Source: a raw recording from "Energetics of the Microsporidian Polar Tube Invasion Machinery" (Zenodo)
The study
The authors examine the energetics of the polar tube, the invasion machinery of microsporidia. In this part they film live Anncaliia algerae spores in a polar tube firing (germination) assay, in media thickened with 0, 0.5, 1, 2, 3 or 4% methylcellulose, which raises viscosity.

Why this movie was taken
It is one of several single-spore recordings at 4%, the highest concentration; 0% is the control. The collection allows comparison of spores across viscosities. One greyscale channel of transmitted light (exact contrast method uncertain), no fluorescent marker; brightness reflects refraction and focus. Single panel, 22.9 µm wide by 75.6 µm high, 0.1524 µm per pixel. 212 frames, 7.59 ms apart (about 132 per second), 0 to 1.60 s; even spacing is assumed because some timestamps lag. Time 0 is only the clip start; the germination trigger, its timing and the temperature are unknown. The authors cropped the clip in space and time around one spore; other spores and tubes may be in view. Objects out of focus may be blurred or missed. Frames were lightly smoothed and faint contrast boosted.

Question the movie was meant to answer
In highly viscous medium, does the spore fire a polar tube within the clip and, if so, when, how far and how fast does it extend, and does anything change in the spore or along the tube?

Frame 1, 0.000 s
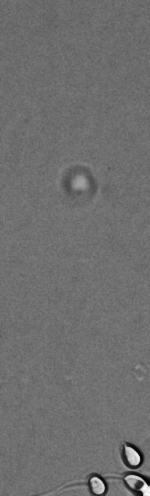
Anncaliia algerae spores are dormant, walled parasite cells, each packed with a long polar tube coiled around the infectious sporoplasm. From other work, a germination trigger is thought to let water in and raise internal pressure. The wall then gives way at the thin apical pole, where the anchoring disc holds the tube, and the tube turns inside out as it shoots forward, so new length is added at its tip. Cargo, including the nuclei, then travels through it. Methylcellulose at 4% should add drag on the tube's outside, testing how much driving force the spore can supply.

The likely subject is the upright, in-focus spore above its two neighbours. Its bright, highly refractile interior suggests that it still holds dense contents, and no tube extends from it. Its upper pole tapers to a point, with a narrow pale gap in the dark outline. This could be the thin apical wall or the very start of firing; one frame cannot tell.

Firing has probably already happened nearby: a thin filament runs past the lower spores, one of which has a dark patch inside that may mark partial emptying, though the filament's parent spore is unclear. A further rounded body, probably another spore, lies out of focus far ahead.

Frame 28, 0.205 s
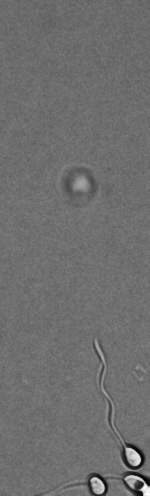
The spore has fired and is turning its polar tube inside out into the thick medium. The pale apical gap in the first frame was probably the exit already opening: a short stub stands there by 0.030 s. The tube then speeds up, from roughly 30 µm/s at the start to about 150 µm/s, and its tip is now about 17 µm in a straight line from the apex. At this stage 4% methylcellulose has not stopped it; the spore's driving force probably still exceeds the total resistance, though why it accelerates cannot be read from shape alone.

The tube advances in a wavy path, and the bends near the spore hold their place while the tip moves on. That supports eversion, with new length added at the tip, rather than a finished tube being pushed out from its base. The spore stays bright and similar in size, so most of its contents are probably still inside, and no cargo is visible in the tube.

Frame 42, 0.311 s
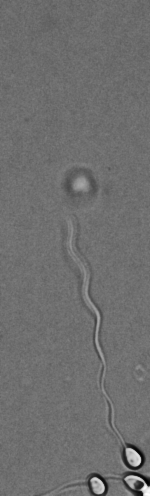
The spore keeps everting its tube and shows no sign of stalling. The tip gains about 19 µm in a straight line, an average near 180 µm/s against about 150 µm/s before, and now lies roughly 36 µm from the apex. Speed fluctuates between frames without a clear slowdown, so the spore still supplies enough driving force even as the tube doubles in length.

Once laid down, each bend stays in place while new ones form at the tip, which strengthens the case for eversion. A stationary outer shaft would probably confine most external drag to the advancing end, which could explain why added length has not slowed it. The not-yet-everted tube sliding inside would still meet friction, but this is not visible.

The distal tube looks broader and fainter because it leaves the focal plane, so this is not evidence of swelling or cargo, and its true length is underestimated. The spore remains bright and similar in size, with no obvious emptying.

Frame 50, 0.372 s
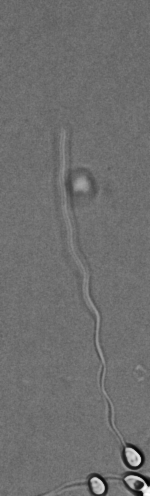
The spore keeps everting its tube at full pace. The tip advances another 13 µm or so, averaging close to 215 µm/s, and now lies about 49 µm in a straight line from the apex. Frame-to-frame speed varies with the uncertain, defocused tip position, but there is no sustained slowdown. The spore's driving force therefore still exceeds the total resistance, consistent with external drag acting mainly at the growing end.

The newest tube runs much straighter than the wavy stretch near the spore. The youngest bend seems to relax slightly as the tip moves on, so the earlier claim that every bend stays fixed holds best for the proximal tube. Fresh tube is probably still flexible enough to settle.

The tube passes beside the out-of-focus body without visibly moving it; they may lie at different depths, so contact is unproven. The spore keeps its outer size, but its interior starts to dim and mottle, while the lower neighbour that shows no tube of its own does not change. The firing spore's contents are therefore probably rearranging or thinning as the tube leaves; no cargo is discernible in the tube.

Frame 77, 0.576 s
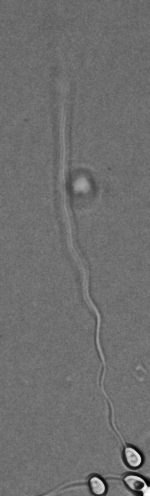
The spore keeps everting its tube, but its forward reach grows ever more slowly. The discernible tip gains about 8 µm by 0.440 s, roughly 115 µm/s against about 215 µm/s before, and then lies about 57 µm in a straight line from the apex. A much fainter, badly defocused continuation carries on to about 61 µm by roughly 0.52 s, at perhaps 65 µm/s. After that the reach stops growing.

Eversion may be finishing, either because the stored tube is running out or because the remaining driving force no longer beats the resistance. However, the far tube is leaving the focal plane, so both the slowing and the halt could reflect growth in depth. The brighter blurred patch near 56 µm probably marks where the tube turns steeply out of focus; it is neither the true tip nor evidence of emerged sporoplasm.

The proximal bends hold their shape, showing no recoil. The spore keeps its size, but its centre darkens clearly and a bright crescent remains around it, while the unfired lower neighbour stays unchanged. That points to contents rearranging, thinning or leaving the spore body, rather than to focus. In the related species *Vairimorpha necatrix*, elongation is followed by a static phase while sporoplasm passes along the tube (PMC10931468); this tube may be entering it.

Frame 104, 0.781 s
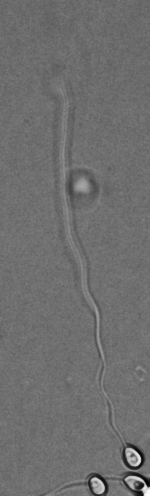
The polar tube has stopped gaining forward reach, but its distal end has not settled. From about 0.61 s the shaft just behind the blurred patch bends sideways, by about 0.4 µm, and by about 0.68 s it forms a clear hook that persists. Beyond the hook, the faint out-of-focus length still ends about 61 µm from the apex, but instead of running straight on it spreads to one side as a widening arc. This distal tube is therefore flexible and still moving slowly through the thick medium.

The spore may be driving a last, slow stretch of eversion that curls sideways or in depth, or pressure may be bending a tube whose tip is held back. Passive relaxation after eversion would also fit. Because the end is so far out of focus, the arc's true length cannot be read, and its blurred patch still does not identify sporoplasm.

The proximal bends nearly hold their shape, and those midway soften slightly. The spore keeps its size while its centre goes on darkening, far more than that of its unfired neighbour. Contents are thus probably still thinning, rearranging or moving into the tube, though nothing can be followed along it.

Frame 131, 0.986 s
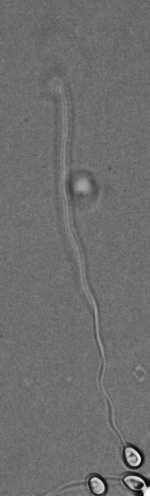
The spore adds no measurable forward reach, so rapid forward eversion still appears to be over. The laid-down tube instead keeps rearranging slowly: the shaft next to the hook drifts by about 0.3 µm toward the hooked side, and the bends midway along it straighten by about 0.1 to 0.2 µm. Because the stretch next to the spore barely moves, this is probably elastic relaxation of a flexible tube, slowed by the viscous medium. A small residual internal pressure or slow flow in the medium could also contribute.

Beyond the hook, the far out-of-focus arc persists and curves further round, so a distal length of tube is probably still curling or changing depth there. The blurred patch at the hook keeps much the same brightness throughout, which fits a bend in the tube rather than cargo collecting at its end.

The spore keeps its size, and the darkening of its centre slows to a small further change. Whatever redistribution accompanied firing is therefore nearly complete in the spore body, yet no object can be followed travelling up the tube and release of the sporoplasm is not established.

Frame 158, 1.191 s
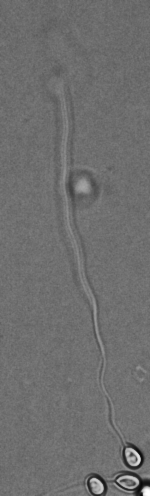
The main spore still adds no measurable forward reach, and the laid-down tube shifts by only a few tenths of a micrometre, with the bends midway along it softening slightly. Such slow movement fits viscous relaxation of a flexible tube better than renewed eversion.

The blurred patch at the hook does not grow into a distinct body. The faint, far out-of-focus arc beyond it persists about 60 µm from the apex, and its far part narrows into a slightly better defined loop, so distal tube probably still lies there and is settling or changing depth. The spore's darkened, mottled centre changes little.

The clearer change is in the lower neighbour next to it, which from about 1.0 s moves about 1 µm toward the other lower spore while its internal dark patch fades. Its tapered pole now clearly meets the thin filament, making it the filament's likely parent, and it moves along the line of that tube. In other spores filmed in this assay, a spent spore is pulled toward its tube soon after the sporoplasm emerges, so recoil of this neighbour's tube is a good candidate. It may also be turning; rotation alone could hide the patch, so emptying is not shown.

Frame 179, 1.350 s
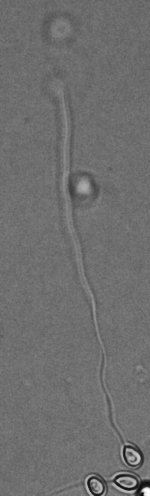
The spore has probably delivered its sporoplasm. Between 1.274 and 1.297 s, a round body abruptly appears about 64 µm from the spore's apex, then stays nearly in place. It sits where the faint, defocused continuation of the tube had been curling, so it probably came out of that hidden end. Its few-micrometre apparent size is enlarged by defocus. A drifting particle is less likely to appear so suddenly and then stop, and other spores filmed in this assay release a similar abrupt round body at the tube's end. No material can be seen moving along the last stretch.

A change of focus begins at about 1.18 s and affects the whole field, but it is mostly over when the body appears and is much slower than its three or four frames. It does explain the spore's sudden greyer look and the pale line in its outline, because the unfired neighbour changes in the same way at the same time. These are not signs of emptying.

From other work, *A. algerae* nuclei elongate in the tube and round up after leaving it (PMC10468886). The bend near the spore straightens by about 0.2 to 0.3 µm, faster than before, perhaps from cargo passage or falling pressure, while the bends midway keep their earlier slow relaxation. Even at 4% methylcellulose, the spore appears to complete delivery after a delay.

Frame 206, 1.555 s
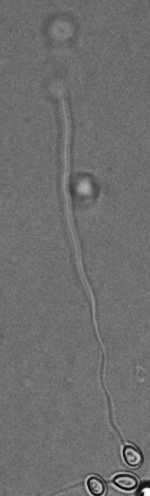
The system has nearly settled: the probable sporoplasm stays where it appeared, about 64 µm from the spore's apex. The round body neither drifts off, moving at most about 0.2 µm, nor clearly enlarges over these 0.2 s. That persistence supports a delivered cell held near the tube's end over a passing particle, although 4% methylcellulose would also slow the drift of any free object. Its dark rim varies slightly, which a small shift in depth could explain. The last stretch of tube stays too blurred to show attachment.

The spore keeps its look and outer size. It is not pulled toward its tube, although in *Vairimorpha necatrix* the tube shortens after cargo emerges (PMC10931468), and some other spores in this assay are drawn forward soon after release. Here the tube may be held by the thick medium, may be free to shorten at its far end, or may not yet have recoiled.

The bends midway along the tube still creep straighter by about 0.1 µm, much as before the body appeared, while the faster straightening near the spore has died down. Slow elastic relaxation therefore continues and may not depend on the cargo; internal pressure cannot be read directly.

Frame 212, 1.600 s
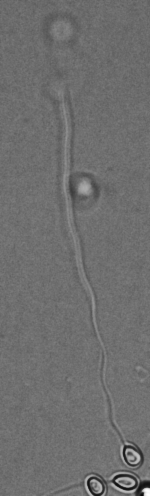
The system does not visibly change in these last 45 ms. The probable sporoplasm stays about 64 µm from the spore's apex, the tube keeps its remaining gentle bends, and the spore keeps its mottled centre inside an unchanged wall. Small flickers in the faint distal tube are no larger than the differences between neighbouring frames. The system therefore appears close to rest, with no sign of further eversion, recoil or a second cargo, though so short an interval could not reveal slow relaxation.

Over the whole clip, the spore fired almost at once, its tube reaching about 57 µm by 0.44 s and, out of focus, about 61 µm by 0.52 s, peaking near 215 µm/s. The spore's centre darkened mostly between about 0.2 and 0.9 s, so its contents probably began to redistribute during firing, and the sporoplasm probably emerged only around 1.28 s. Thus 4% methylcellulose did not prevent firing or, apparently, delivery; whether it slowed either step needs the 0% control. The blurred last stretch still leaves the final length and attachment unproven.

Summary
A microsporidian spore stores a coiled polar tube around its sporoplasm. In other work, internal pressure is thought to turn this tube inside out and then send the infectious cargo through it. Here, the *Anncaliia algerae* spore had a short stub at its apex by 0.030 s. Its tube sped up from about 30 to 215 µm/s and reached roughly 57 µm in a straight line by 0.440 s. Bends near the spore held while the tip advanced, supporting eversion at the tip. A faint, defocused continuation reached about 61 µm by 0.52 s, then curled sideways beyond a hook that formed from about 0.61 s. Meanwhile the spore's centre darkened, mostly between 0.2 and 0.9 s, far more than in an unfired neighbour, so its contents probably rearranged or thinned. Between 1.274 and 1.297 s, a round body appeared about 64 µm from the apex, where that hidden tube had curled, and stayed there; it is probably the delivered sporoplasm. The abrupt greying of all the spores from about 1.18 s is a change of focus and does not show emptying.

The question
The movie answers largely. The spore clearly fires in 4% methylcellulose: no tube at 0.000 s, about 49 µm of straight-line reach at 0.372 s, about 57 µm by 0.440 s and about 61 µm by 0.52 s. Peak speed was near 215 to 225 µm/s between 0.311 and 0.372 s. Path length exceeds straight-line reach, and defocus hides the final length and stopping time. In the spore, the centre darkens (compare 0.205, 0.576 and 0.986 s). Along the tube, the end hooks (0.781 s) and bends soften (compare 0.372 and 1.350 s), still creeping at 1.555 s. Delivery is probable from the round body at 1.350 and 1.600 s, but no cargo is seen moving in the tube. Two spores in 0% medium peaked faster, at about 310 to 320 µm/s, but three spores cannot establish an effect of viscosity.

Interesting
1. The tube accelerates as it lengthens. External drag may act mainly at the advancing tip, or resistance at the exit may fall after opening. The acceleration is fairly certain, its cause is not; two spores in 0% medium also started slowly, so high viscosity is not required. Tracking path length in three dimensions across viscosities, alongside a drag model, would test this.

2. About 0.75 s separates the end of forward reach from the round body's appearance. One spore in 0% medium shows a similar wait of about 0.8 s, so the pause need not come from viscosity. Sporoplasm passage may be a slower, separate step, as in the static phase described in *Vairimorpha necatrix* (PMC10931468), or hidden eversion may fill part of it. Confidence is good that a delay exists, low in its cause. Labelled nuclei and sporoplasm membrane, filmed at several depths, would show when cargo enters and leaves.

3. The spore's interior darkens while the tube fires and for about 0.4 s afterwards, well before the round body appears. Dense contents may move into the tube early, water may dilute them, or they may simply rearrange. The change is fairly certain because the unfired neighbour barely shares it; its meaning is not. Labelled cytoplasm with measured spore volume would separate these.

